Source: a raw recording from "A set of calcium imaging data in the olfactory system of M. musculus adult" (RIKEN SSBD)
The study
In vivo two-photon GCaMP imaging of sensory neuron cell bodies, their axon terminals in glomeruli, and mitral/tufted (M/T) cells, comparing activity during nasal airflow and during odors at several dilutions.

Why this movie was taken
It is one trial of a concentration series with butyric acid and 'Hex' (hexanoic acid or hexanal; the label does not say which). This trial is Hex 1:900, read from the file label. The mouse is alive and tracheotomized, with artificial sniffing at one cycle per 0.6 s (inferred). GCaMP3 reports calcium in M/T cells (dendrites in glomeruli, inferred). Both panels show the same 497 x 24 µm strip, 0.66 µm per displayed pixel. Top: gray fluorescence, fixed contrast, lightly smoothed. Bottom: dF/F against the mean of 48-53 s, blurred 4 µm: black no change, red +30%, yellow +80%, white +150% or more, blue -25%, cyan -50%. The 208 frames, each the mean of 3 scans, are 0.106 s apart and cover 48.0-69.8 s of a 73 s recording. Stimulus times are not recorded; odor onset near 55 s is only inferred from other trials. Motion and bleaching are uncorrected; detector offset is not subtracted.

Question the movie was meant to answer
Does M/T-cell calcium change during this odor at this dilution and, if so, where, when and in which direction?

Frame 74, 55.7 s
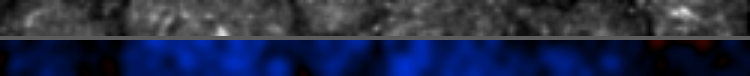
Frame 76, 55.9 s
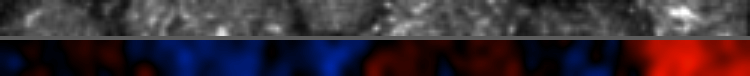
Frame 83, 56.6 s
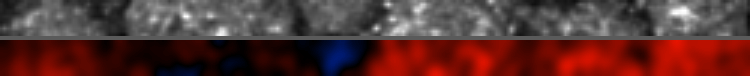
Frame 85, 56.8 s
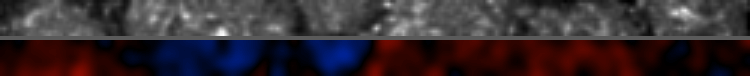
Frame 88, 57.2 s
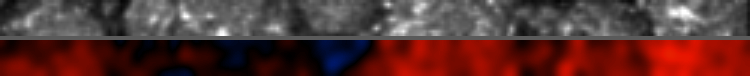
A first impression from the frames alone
On the first odor sniff one glomerulus is excited while most of the strip loses its airflow response. Seen: at 55.4 s the right-end glomerulus is about twice its earlier peaks while the broad left and mid-strip glomeruli are already below their means and the other right-half glomeruli barely reach theirs. By 55.7 s almost the whole strip is low. The glomerulus just right of mid-strip, among the strongest responders by 57.8 s, is about -12% here, then recovers. Established: periglomerular and short-axon cells can inhibit sensory terminals and tufts within and across glomeruli. Inference: a fast, broad inhibition recruited by the earliest-responding glomeruli may cancel one airflow response before slower receptor inputs overcome it, a first-come competition. A valve-switch dip in airflow is a serious alternative, but it would have to spare the right end or be hidden there by strong odor input.

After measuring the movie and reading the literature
First odor sniff silences some glomeruli, excites another
In one mouse's smell center, the first sniff of an odor strongly excited one or two spots while most other spots in view lost or weakened their usual response to airflow, in all five trials examined; what causes this was not tested.

What is missing comes first: there is no blank trial, no airflow record, no drug or sensory-terminal imaging, and only one mouse. The pattern is seen; its cause is untested.

Before odor, the glomeruli of this strip brighten once per 0.6 s artificial sniff. On the first sniff after about 55.0 s this shared rhythm breaks up. In the main trial the right-end glomerulus doubles its peak to +50%, while the broad left patch and mid-strip glomerulus show no response (amplitudes 1.1 and -1.1 against 14.5 and 10.6) and the right-half glomeruli are weakened. Over five trials, 22 of 23 ROI-trials not excited at once fell below their own pre-odor minimum; several left-side cases are marginal and the left edge in Hex 2700 was normal. The strip-wide form at 55.7 s is mostly the trough between sniffs, and mid-strip suppression lasts much longer than two sniffs.

The map depends on the odor: the mid-strip glomerulus is lost in 3 of 3 Hex trials and excited in 2 of 2 butyric trials, while its right neighbor is weakened by Hex and nearly silenced by butyric acid. This favors odor-evoked suppression. Against it, the left patch falls to a similar level in all five trials, as a shared airflow dip would predict. Odor offset is a mixed control: the left patch rises in 5 of 5, but the mid-strip glomerulus in Hex 900 and its right neighbor in Hex are low. An onset-only valve transient therefore remains possible.

Display and averaging are unlikely to create the loss: I used the gray panel, and 0 or 1 of 61 pre-odor windows was as flat in the left patch. Averaging three scans, smoothing and a narrow strip do limit timing and hide depth. In-plane motion is excluded, but pattern correlation drops in part of the left patch and in R2, so a local focus change is not.

First-come competition is not shown. In Hex, excitation and loss start in the same or adjacent frames, and the lost left patch normally leads the right end by 27-51 ms; only in butyric acid does the right end lead.

Nearest opened work, PMC12236928, already shows early glomeruli suppressing later ones. What remains is the loss of the airflow response on the first odor sniff. The probable source (Iwata 2017) could not be read and may plot it.

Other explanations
1. First-come competition (a specific version of the best explanation). About 20%, inside the 70%. For: in 2/2 butyric trials the right end rises one or two frames before the suppression. Against: in 3/3 Hex trials rise and loss start in the same or adjacent 0.106 s frames, and LP, which is lost, normally peaks 27-51 ms before the right end in 5/5 trials.

2. Receptor-level or presynaptic loss of sensory drive (also inside the 70%). About 30%. For: glutamate input usually falls with M/T calcium (PMC8059884). Against: nothing here decides; sensory terminals were not imaged.

3. Valve-switch airflow dip at onset. About 25%, possibly partial. For: LP depth similar in every trial; no blank. Against: right end enlarged in 3/3 Hex, L normal in Hex 2700, RM depth odor-dependent, long suppression in MID. The offset comparison is mixed and weaker than I first wrote: at 60.9-61.5 s LP peak-to-trough rises in 5/5 (1.10-2.61 of normal), but MID is 0.49 in Hex 900, L is 0.79 in Hex 100 and RM is 0.78-0.85 in two Hex trials; by the flank measure RM is below its pre-odor minimum at all 3 offset cycles in 3/3 Hex. Odor excitation is ending then, so offset does not settle it.

4. Focus change, motion, splice or display. About 5%. In-plane motion and repeats excluded; local focus change not excluded.

5. Trough read as loss: explains the strip-wide blue at 55.7 s, not the flat LP and MID traces.

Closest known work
Nearest: PMC12236928 (preprint, passages read). Same: mitral/tufted cells of later-activated glomeruli are suppressed by earlier-activated ones, within about 30 ms and for over 180 ms. Differs: identified glomeruli driven by light or odor, order controlled. Left as new here: loss or weakening of the airflow-locked response itself on the first odor sniff, in one mouse, without a demonstrated cause.

PMC8059884 (passages read): M/T calcium suppression usually comes with reduced glutamate input; little evidence for lateral inhibition. No first-sniff loss of an airflow rhythm in the passages read.

PMC6597857 (passages read): inhalation-linked M/T suppression, sparse at 0.25 Hz; clean-air responses rare.

PMC11908152 (passages read): in awake M/T glomeruli, more excitation goes with more suppression in others; concentration functions, not sniff timing.

PMC7378796 (passages read): early post-inhalation hyperpolarization in putative tufted cells.

PMC7335155 (passages read): antagonism between odors in sensory neurons, not airflow.

Not opened: Economo 2016 (PMC6474342, not in the open collection); Inagaki 2020, seen only as a citation; Iwata 2017.

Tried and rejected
- Strip-wide inhibition at 55.7 s: rejected as mainly a trough.
- In-plane motion, repeated frames: excluded.
- Focus: tested by pattern correlation and sharpness. RE and L nearly unchanged in Hex, LP left half and R2 changed; not settled.
- Offset as a valve control: mixed, not decisive. The fixed-period flank measure drifts out of phase late in the trial, so late counts in a check are unreliable.
- Does suppression follow the right-end response in Hex? Not resolved at 0.106 s.
- Peak-to-trough for RM in the main trial is 0.89 of normal, against the claim; it includes the deep later trough, and the flank measure gives 13.9 against 23.9. I call RM weakened only.
- Sampling phase or averaging: 0 or 1 of 61 overlapping pre-odor windows is as flat as the LP first sniff, so three-scan averaging does not make the loss; it does limit the timing.
- Dilution trend: one trial per dilution, not claimed.

